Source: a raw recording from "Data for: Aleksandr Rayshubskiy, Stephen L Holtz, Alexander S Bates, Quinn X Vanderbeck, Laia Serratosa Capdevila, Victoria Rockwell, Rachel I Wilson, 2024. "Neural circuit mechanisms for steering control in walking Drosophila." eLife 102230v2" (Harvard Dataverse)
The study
The authors study neural circuits for steering in walking Drosophila. This deposit holds 177 two-photon trials of the central complex, from four experimental and four control flies. Labels suggest that pump puffs (presumably ATP) were meant to activate P-EN1 neurons through the ATP-gated channel P2X2; controls seem to lack the P-EN1 driver.

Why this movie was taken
It is one routine trial of that set, not chosen for what it shows. Living fly, inferred tethered on a ball; walking is not shown. Top: green is inferred GCaMP6f in E-PG compass neurons, magenta is the red detector (source unknown). Bottom: green dF/F of the same field, black-red-yellow-white for 0 to 2.3, relative to each pixel's 20th percentile. 250 frames, 0.2421 s apart, 0 to 60.5 s. Inferred puffs at 4.5, 19.9, 31.9 and 50.4 s; substance, dose and site are not recorded. Each frame averages 3 volumes of 16 planes, so depths overlap. Smoothed, no motion correction: brain movement can change dF/F. The neuropil is not named (possibly the ellipsoid body seen obliquely); scale and orientation are unknown.

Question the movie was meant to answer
Does the level or position of calcium signal in the labelled neurons change over the trial, and is any change related in time to the puffs?

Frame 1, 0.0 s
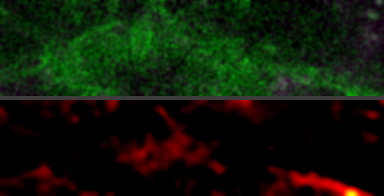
The E-PG neurons act as the fly's compass. In other work, each sends dendrites into one wedge of the ring-shaped ellipsoid body and an axon to the protocerebral bridge and gall (PMC5440168). Mutual excitation and broad inhibition confine activity to one bump, whose position tracks heading. P-EN1 neurons receive E-PG input in the bridge and return it to the ellipsoid body shifted to one side, so the more active side during a turn pushes the bump around. If the puffs carry ATP and P-EN1 cells express P2X2, they should depolarise P-EN1 cells and, through them, raise or displace E-PG calcium.

The first puff is still 4.5 s away, so this is the circuit's unstimulated state. GCaMP6f outlines a broad, dim arch of E-PG neurites, probably part of the ellipsoid body seen obliquely, and no part of it is clearly more active than the rest. The brain sits displaced from its usual place in this frame, which puts bright neurites over normally dim tissue. That probably explains the high dF/F along a thin strand at one end of the arch, and much of the faint patch near the arch's inner edge, so neither can yet be read as a heading bump. The strand is probably a neurite bundle leaving the neuropil.

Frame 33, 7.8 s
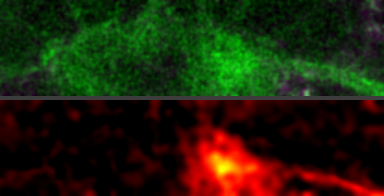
The E-PG population has gone from weak, wandering activity to one strong, compact focus, and the switch brackets the first puff. Before it, faint activity favoured the upper strand-side limb at about 1.5 and 2.9 s and the crown by 3.4–3.9 s. The brain jumped at 1.7 and 3.4 s, but the wandering is also seen between those jumps, so the bump, if that is what it is, already shifts unaided. Calcium low in the strand-side limb began rising within about 0.3 s of the puff and was high by 5.1 s, while the crown had fallen quiet. It stayed high and, by 7.8 s, had crept back up the limb.

The arch's outline barely moved after the puff, so this is probably real calcium. Losing one site while gaining another fits a bump relocating under mutual inhibition, perhaps driven by P-EN1 cells depolarised through P2X2. A turn or faster walking could do the same, and one puff cannot separate them.

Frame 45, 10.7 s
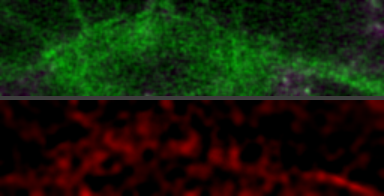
The E-PG population is losing its strong focus, ending with weak calcium spread over the crown and the opposite limb. The decline is uneven: dF/F in the active limb fell sharply from 7.8 to 8.7 s, partly recovered at 9.2 s while extending toward the crown, then faded until no compact peak stood out at 10.7 s. GCaMP6f normally decays within a fraction of a second, so the slow fall and rebound probably mean that firing waned in steps rather than the indicator simply relaxing.

No puff falls in this interval. Drive from the first puff could be wearing off as ATP clears or P2X2 desensitises; equally, the fly may have slowed, since E-PG bumps weaken during standing in other work. The faint activity beyond the crown may be the bump moving on at low amplitude, but it barely exceeds the flicker.

The strand largely dimmed with the limb, so it may carry some real calcium from these neurons, although it brightened slightly at the end.

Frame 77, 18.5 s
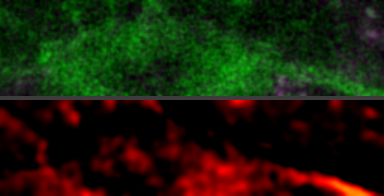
With no puff, the E-PG population moves its activity between the two limbs of the arch and ends the sequence with a distinct burst. Calcium rises low in the strand-side limb by 11.9 s, is concentrated in the opposite limb at 13.4 s and more weakly at 14.6 s, then returns to the strand-side limb at 15.8 s and peaks there at about 16.3 s, close in strength to the focus after the first puff, before fading by 17 s. Each time the vacated limb quiets, as expected if broad inhibition allows one bump. The fly is probably turning, with P-EN1 input carrying the bump round, although the path between limbs is unresolved and walking is not shown. A brief spontaneous burst in the limb that lit up after the first puff weakens the case that the puff caused that focus.

Activity is diffuse at 17.3 s. By 18.5 s, the whole brain has shifted: the arch outline and red-detector landmarks move together, so the strand's very high dF/F here is displacement. The strand-side limb also brightens in GCaMP6f itself, so some activity there is probably real, still before the second puff.

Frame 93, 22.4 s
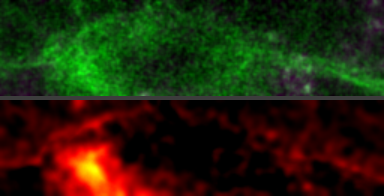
The E-PG population forms a strong focus again around the second puff, then carries it to the other limb. The brain shift at 18.5 s had reversed by 19.2 s and the strand's dF/F fell with it, which supports displacement there. Calcium was weak and diffuse at 19.7 s. By 20.4 s, about 0.5 s after the puff, the low strand-side limb was strongly active, and GCaMP6f itself brightened there while the arch's outline stayed in place.

This latency resembles the first puff's and strengthens the case for P-EN1 drive through P2X2, although a fly startled into walking or turning could do the same.

The focus then slid downward and spread along the lower edge of the field by 21.1 s. Both limbs were moderately active at 21.6 s, and only the opposite limb was strong at 22.4 s. The crown stayed quiet, so the bump probably travelled round the lower part of a ring lying partly outside the view. A jump between limbs remains possible. Continued asymmetric P-EN1 input or a turn could power this.

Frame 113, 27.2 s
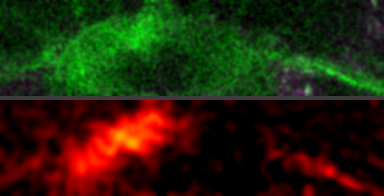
The E-PG population holds its activity in the limb away from the strand for about 4 s, then moves it up to the crown. Calcium there peaks at 22.6 s, falls by about half and stays low until 24.1 s, rebounds to slightly above the first peak by about 25 s, and stays high through 25.5 s before easing by 26.5 s. Returning to nearly the same place fits a ring circuit that keeps its heading estimate while overall gain changes, perhaps as the fly pauses and resumes walking.

By 27.2 s the focus has spread along the upper limb into the crown, weaker and broader, and GCaMP6f itself brightens at the crown. A turn, with asymmetric P-EN1 input, probably moved it. Continuing in the same sense from strand-side limb to opposite limb to crown supports, without proving, the lower route I proposed.

The rebound comes nearly 5 s after the second puff, so it is unlikely to be a direct response. The strand brightens as activity reaches the crown, at a moment when the brain is nearly still, so it probably carries calcium from these neurons.

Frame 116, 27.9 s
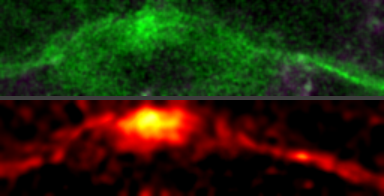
The E-PG population finishes moving its activity from the limb away from the strand into the crown, and gathers it into a single strong focus. The trailing part in the limb fades progressively while the crown strengthens, most steeply between 27.5 and 27.7 s, and GCaMP6f itself stays bright there. Unlike the earlier unresolved relocations, this one passes through adjoining neurites, as expected when P-EN1 cells push a bump step by step around the ring. Recurrent excitation and broad inhibition would then sharpen it. A turn with faster movement could explain both the shift and the added strength, since E-PG bump amplitude varies with turning speed in other work (PMC5440168).

This comes about 8 s after the second puff and 4 s before the third, so a spontaneous change is likelier than a puff response.

Thin neurites along both flanks of the arch also brighten. The brain drifts slightly by 27.9 s and may sharpen their edges, but the strand was already brightening while the brain was still, so it probably carries some of the calcium of the E-PG cells active at the crown.

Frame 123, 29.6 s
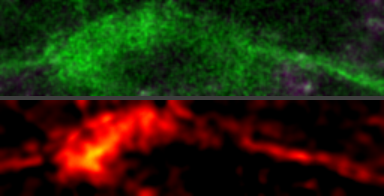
The E-PG population reverses course, carrying its activity from the crown back down the limb away from the strand. The crown focus peaks at 28.2 s and drops sharply by 28.4 s. Calcium then stretches along the limb by 29.2 s, and at 29.4 s both ends are active with weaker signal between them. By 29.6 s the limb is strongest, with GCaMP6f itself brighter there, and the crown is fading but not silent.

Activity again passes through adjoining neurites, so the fly has probably turned the opposite way, with the balance between the two P-EN1 sides flipping. The lower, elongated profile could be a less sharply confined bump, or calcium lingering in E-PG cells it has just left.

The brain drifts a little further by 28.4 s and then holds, too small and too steady a change to produce the crown's peak or the return down the limb. The strand peaks with the crown at 28.2 s and dims with it, as expected if it carries calcium from those cells. The return ends over 2 s before the third puff, showing that directed relocation in either sense needs no immediate puff.

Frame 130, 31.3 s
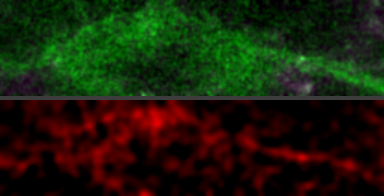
The E-PG population first completes its return to the limb away from the strand, then loses the focus. By 29.9 s calcium peaks there while the crown fades, and at 30.1 s the focus is narrower, with the crown dim. That supports the elongated profile at 29.6 s being a bump in transit with calcium lingering behind it; recurrent excitation and broad inhibition probably sharpened it afterwards.

Between 30.1 and 30.6 s the limb's calcium drops steeply, fast enough to follow GCaMP6f decay after firing falls. The crown partly recovers, as if a weakened bump drifted back, but by 31.3 s only faint, diffuse activity remains, slightly stronger at the crown. The arch and red-detector landmarks barely move, so this is probably a real loss of drive, perhaps because the fly slowed or stopped.

The strand dims while the limb peaks and stays dim afterwards, so it does not follow this limb; its brightness goes with the crown. The third puff, about 0.6 s away, should meet a quiet circuit, as the second did.

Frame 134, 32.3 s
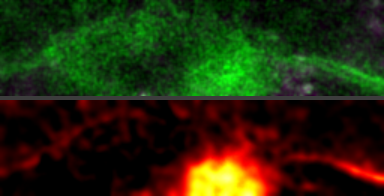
The E-PG population abandons weak activity at the crown and builds a strong focus low in the strand-side limb, just after the third puff. Calcium near the crown strengthens slightly until 31.8 s; by 32.1 s, about 0.2 s after the puff, it is falling while the limb begins to rise. The limb then surges by 32.3 s, with GCaMP6f itself much brighter and the crown nearly silent.

The focus lands where it did after the second puff, with no bump seen passing through the neurites between, unlike the stepwise moves at 27–30 s. In other work, ATP on P2X2-expressing P-EN1 cells in one bridge glomerulus resets the E-PG bump to a set position. That now seems likelier here than a turn: local P-EN1 drive probably excites one wedge, and broad inhibition silences the rest. A startle remains possible without walking data or controls.

The strand shifts slightly, but such small brain movement could not create so broad a focus.

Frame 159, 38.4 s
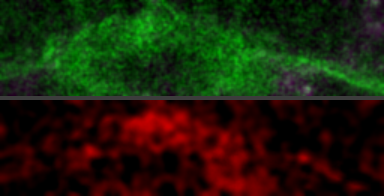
The E-PG population drives the puff-linked focus to its strongest level so far, then gradually lets it go. By 32.6 s, about 0.7 s after the puff, calcium saturates the dF/F scale over half of the lower strand-side limb and stays there until 33.3 s, extending up the limb, while the rest of the arch stays quiet, as expected if broad inhibition suppresses competing wedges. It drops in the half second after 33.3 s, holds a plateau at about two thirds of the peak until 34.7 s, and is only modest by 35.5 s. Activity above half its peak lasts about 2.7 s, and GCaMP6f relaxes faster than this, so firing probably outlasted the puff and waned as ATP cleared or P2X2 desensitised. Recurrent excitation may have prolonged it, and slowing of the fly could contribute to the fall.

Afterwards the circuit settles on no strong site: weak calcium occupies both lower limbs at 36.4 s, favours the strand-side limb at 37.4 s, and spreads into the crown by 38.4 s. That resembles the diffuse state after the first puff's focus.

The strand brightens and dims with the limb while nearby landmarks hold still, so it probably carries some real calcium here, unlike its displacement-driven peak at 18.5 s.

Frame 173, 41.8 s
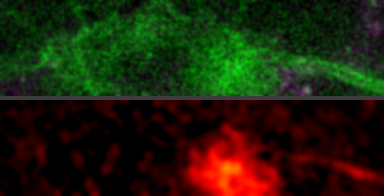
The E-PG population fires in bursts from one limb, flaring, nearly falling silent and flaring again, with no puff for at least 7 s. Weak activity split between the crown and strand-side limb becomes a strong focus in that limb by 38.9 s, with a fading tail toward the crown. Calcium declines to near silence by 40.1 s, returns at 40.6 s, dips at 41.1 s and is strong again at 41.8 s, lower in the limb. GCaMP6f itself brightens with each peak while the arch and landmarks barely move, so these are probably real changes in firing.

Reappearing in nearly the same place suggests the ring keeps its heading estimate while overall gain fluctuates, perhaps with bouts of walking; the downward drift could reflect small turns. The third puff may have set this position, but the limb was also active before the second puff, so location alone is weak evidence of P2X2 drive.

The strand stays dim through all these bursts, so it is only weakly tied to activity in this limb.

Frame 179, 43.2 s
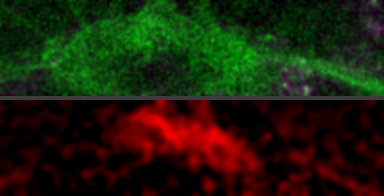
The E-PG population holds its burst in the strand-side limb for another 0.7 s, then moves its activity up toward the crown. The focus edges up the limb and peaks at 42.5 s. It eases by about a fifth at 42.8 s, and by 43.0 s calcium has spread into the crown. At 43.2 s a weaker, continuous band joins the crown to the upper limb; the limb's lower part has quieted, and GCaMP6f itself brightens at the crown.

Activity passes through adjoining neurites, now on the strand side of the arch, as expected if P-EN1 cells push the bump during a turn. With no puff for 11 s, this is probably spontaneous. It contrasts with the third puff, when the same limb lit up without visible passage from the crown, which modestly favours a reset there.

The band's width may reflect calcium lingering in E-PG cells the bump has left, or a less confined bump. The brain holds still throughout, so movement does not explain the shift.

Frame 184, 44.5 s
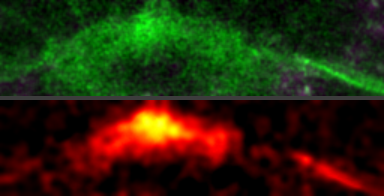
The E-PG population holds its bump between the crown and upper strand-side limb for about 0.7 s, then strengthens it abruptly and carries it over the crown. Through 44.0 s calcium rises only modestly, favouring the upper limb, and its edge on the far side of the crown draws back slightly. It surges by 44.2 s, and by 44.5 s the peak sits at the crown, with GCaMP6f itself brighter there, a weaker tail in the upper strand-side limb and new activity entering the opposite limb.

Higher gain and movement arriving together suggest that the fly began a faster turn, with one P-EN1 side pulling the bump forward while recurrent excitation strengthened it. The travel continues in the sense seen from crown to opposite limb at 28–30 s. With no puff for over 12 s, this is probably spontaneous.

The strand brightens as the surge develops, while the red-detector landmarks neither move nor dim. A shift in depth is therefore unlikely, and the strand probably carries calcium from the E-PG cells active at the crown.

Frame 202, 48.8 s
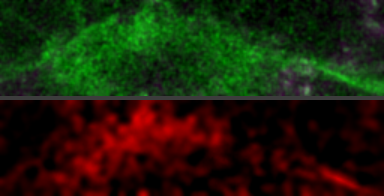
The E-PG population keeps its activity anchored at the crown, extends it twice into the limb away from the strand, then lets it fade. By 45.2 s the tail in the strand-side limb has gone and the peak leans toward the opposite limb. At 45.9 s the focus has contracted to a weaker crown patch, but by 47.4 s calcium reaches low into that limb while the crown stays strongest. So the crossing I described at 44.5 s did not become a full relocation.

Small turns in alternating directions, with P-EN1 input nudging the bump out and back, could explain this. The crown stays bright beside the limb at 46.7 and 47.4 s, longer than GCaMP6f decay alone should allow, so the band is probably one wide bump. E-PG bumps elsewhere span about 100° of the ring (PMC5440168), so this need not mean that inhibition has loosened.

The extension into the limb withdraws by 48.1 s while the crown holds its level to about 48.4 s; by 48.8 s calcium is weak and diffuse there too, while the arch barely moves. Drive probably fell, perhaps as the fly slowed. The fourth puff is still 1.6 s away and cannot be the cause.

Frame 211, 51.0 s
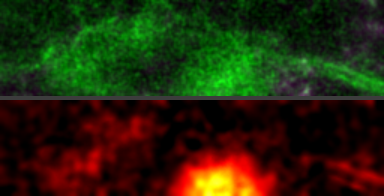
The E-PG population rebuilds a bump at the crown, then abandons it for a strong focus low in the strand-side limb, just after the fourth puff. Calcium gathers at the crown by 49.6 s, leans into the upper strand-side limb at 50.1 s and draws back by 50.5 s, when the crown flares. That wavering began before the puff, so it probably reflects small turns. The flare falls at about the moment of the puff and could be spontaneous or an early effect; the brain is still, so it is probably real calcium.

At 50.8 s both sites are active together, the crown fading and the low limb rising, with the upper limb between them dim. By 51.0 s, about 0.6 s after the puff, the crown is nearly quiet and GCaMP6f itself brightens low in the limb. This is a jump and not a slide: other work describes a new bump emerging before the old one disappears when local stimulation displaces it far (PMC9286743). All four puffs have now been followed by activity here within about 0.6 s, this time displacing an already strong bump. That favours P-EN1 drive through P2X2 exciting a fixed wedge while broad inhibition silences the rest. A startle remains possible.

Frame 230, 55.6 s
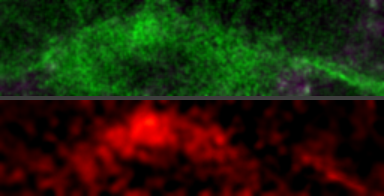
The E-PG population holds the puff-linked focus for about 3 s, loses it, and regains weaker activity at the crown, where the bump sat before the puff. The low strand-side focus peaks at about 51.5 s, roughly 1 s after the puff, and is already falling by 51.8 s. Calcium drops by half by 52.5 s, rebounds higher in the limb with a second peak at 53.0 s, eases by 53.5 s, and is weak and diffuse by 54.9 s. The rebound argues against ATP clearance or P2X2 desensitisation alone; fluctuating gain, perhaps from walking, probably adds to it. During it a weaker second patch lights up in the opposite limb at 53.0–53.2 s, so inhibition does not fully silence the far side of the ring. The upward creep resembles that after the first puff and may reflect P-EN1 input carrying the bump again.

By 55.6 s GCaMP6f itself brightens at the crown, with weaker activity in the upper strand-side limb. In other work, flies turn back toward their former heading after a virtual rotation moves the bump (PMC10881393), which could explain the return; chance is also possible, as the crown is often active. Its path is unclear through the diffuse phase. The brain stays still, so movement does not account for the crown's rise.

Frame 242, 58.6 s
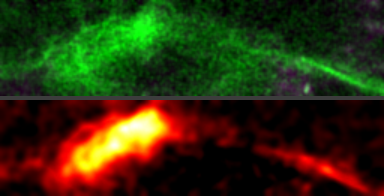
The E-PG population idles at low to moderate activity for about 2.5 s, then fires its strongest burst not closely tied to a puff. From 55.6 to 58.1 s calcium stays mostly around the crown, spilling briefly into either limb and weakening by about a third, without disappearing, at 56.6 s. By 58.1 s it leans into the upper strand-side limb; half a second later the crown and the limb away from the strand surge together, with GCaMP6f itself much brighter, while the strand-side limb falls quiet.

A sudden, fast turn probably raised gain and let P-EN1 input sweep the bump across the crown, with broad inhibition silencing the vacated side. The long focus covers roughly 80–100° of the ring, close to the usual E-PG bump width of about 100° (PMC5440168), so it may be one ordinary bump; a sweep averaged within the frame is the alternative.

This comes about 8 s after the fourth puff, so near-saturating calcium is not a signature of P2X2 drive; timing and site remain better evidence. The unsettled crown activity weakens my heading-restoration idea. The strand brightens with the crown while the brain stays still, so it probably shares this calcium.

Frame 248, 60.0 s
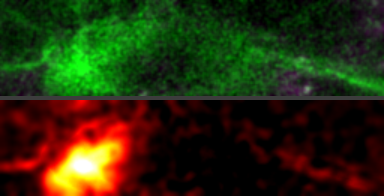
The E-PG population completes its move from the crown into the limb away from the strand, and packs its activity into one focus there. The long band persists to 59.0 s while its peak slides down the limb. The crown then drops steeply by 59.3 s as calcium in the limb saturates the dF/F scale, and the focus stays compact to 60.0 s, easing slightly at the end. GCaMP6f itself brightens in the limb while the arch's outline barely moves, so a continuing turn, with P-EN1 input advancing the bump and broad inhibition silencing the crown, is likely.

Because the band lasted about half a second, averaging within one frame cannot explain it; one bump of ordinary width, or calcium lingering behind a moving one, fits better.

Nearly 10 s after the last puff, this saturating focus again shows that strength does not identify P2X2 drive. The strand dims with the crown while a thin neurite beside the active limb brightens with that limb, and the brain stays still. Each bundle probably carries calcium from E-PG cells of its own side of the arch, the strand chiefly from those near the crown.

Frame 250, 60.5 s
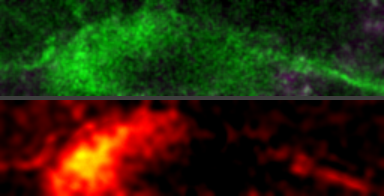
The E-PG population starts to loosen its focus and spread activity back toward the crown as the trial ends. Calcium in the limb away from the strand eases from its saturating peak, gradually over about half a second, while a weaker band climbs the upper limb and reaches the crown by 60.5 s, where GCaMP6f itself brightens. The crown was quiet at 60.0 s, so this is new firing there and not calcium left from the earlier sweep; calcium still in the limb may be partly lingering. The fly has probably begun turning back, with P-EN1 input reversing, though a weakening, less confined bump would look similar at first. The neurite beside the limb dims with the limb while the brain stays still, so the spread is probably real.

Over the trial, the bump often moved unaided, but all four puffs were followed within about 0.6 s by activity low in the strand-side limb. That favours P2X2-driven P-EN1 input, without excluding startle.

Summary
E-PG neurons form the fly's compass. In other work, recurrent excitation and broad inhibition hold one activity bump, which P-EN1 input shifts round the ring during turns. Here calcium was weak and wandering until the first puff (4.5 s), then strong low in the strand-side limb by 5.1 s. It faded by 10.7 s, and activity then moved between limbs without a puff, ending in a strand-side burst at 16.3 s. After the second puff (19.9 s) the strand-side limb lit up by 20.4 s. Activity later reached the opposite limb (22.4 s), the crown (27.2–28.2 s) and the limb again (29.6 s). The third puff (31.9 s) was followed by a strand-side focus that saturated from 32.6 to 33.3 s, and unprompted bursts there at 38.9–42.5 s preceded a move to the crown. The fourth (50.4 s) displaced a crown bump by 51.0 s, but crown activity had returned by 55.6 s. A final spontaneous burst crossed to the opposite limb (58.6–60.0 s), then spread back crownward.

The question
Yes, both level and position of E-PG calcium change, and part of the change is tied to the puffs. After all four puffs, calcium low in the strand-side limb began rising within about 0.4 s and was strong within about 0.6 s (5.1, 20.4, 32.3 and 51.0 s). Only one rise at this site away from puffs, the burst peaking at 16.3 s, matched the smallest puff response. In two other trials of this fly, all nine puffs were followed by a rise at the same site within about 1 s, mostly while the opposite limb or crown was active beforehand. Two control flies, over 17 puffs, showed no consistent rise anywhere. This favours P2X2-driven P-EN1 input exciting a fixed wedge, and makes a general startle or a chance turn less likely. The substance, dose and site remain inferred, walking is not shown, and only two controls were compared. Location or strength alone proves nothing: the same limb was active without an immediate puff (16.3, 38.9–42.5 s) and in a no-puff trial, and equally strong activity arose elsewhere nearly 10 s after a puff (59.3–60.0 s). Brain movement distorts dF/F mainly at 0, 1.7 and 18.5 s; later, the strand's brightness mostly follows the crown and probably carries real calcium.

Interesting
First, spontaneous moves often passed through adjoining neurites (27.2–29.6, 43.0–44.5 s), whereas the third puff's focus appeared without visible passage, and at the fourth the old and new sites were active together (50.8 s) with the limb between them dim. Puffs may reset the bump instead of rotating it, as described for large displacements by local stimulation (PMC9286743). Moderately confident; very fast passage, or passage round the unseen part of the ring, could be missed. Test with faster imaging of the whole ring.

Second, activity collapsed and returned near the same place (22.6–25.5, 38.9–41.8 s). The heading estimate may persist while gain fluctuates, perhaps with walking. Moderately confident about the pattern, unsure of the cause. Test by aligning bump strength and position with ball rotation.

Third, the foci after the third and fourth puffs reached their peaks about 0.7–1.4 s and 1 s later, and stayed above half strength for roughly 2.7 s in all, longer than GCaMP6f decay explains (about 0.6 s time constant, PMC5440168). Lingering ATP or recurrent excitation could sustain them. Low confidence, because the fourth rebounded. Test by varying puff duration, imaging P-EN1 and E-PG cells together, and silencing E-PG output.

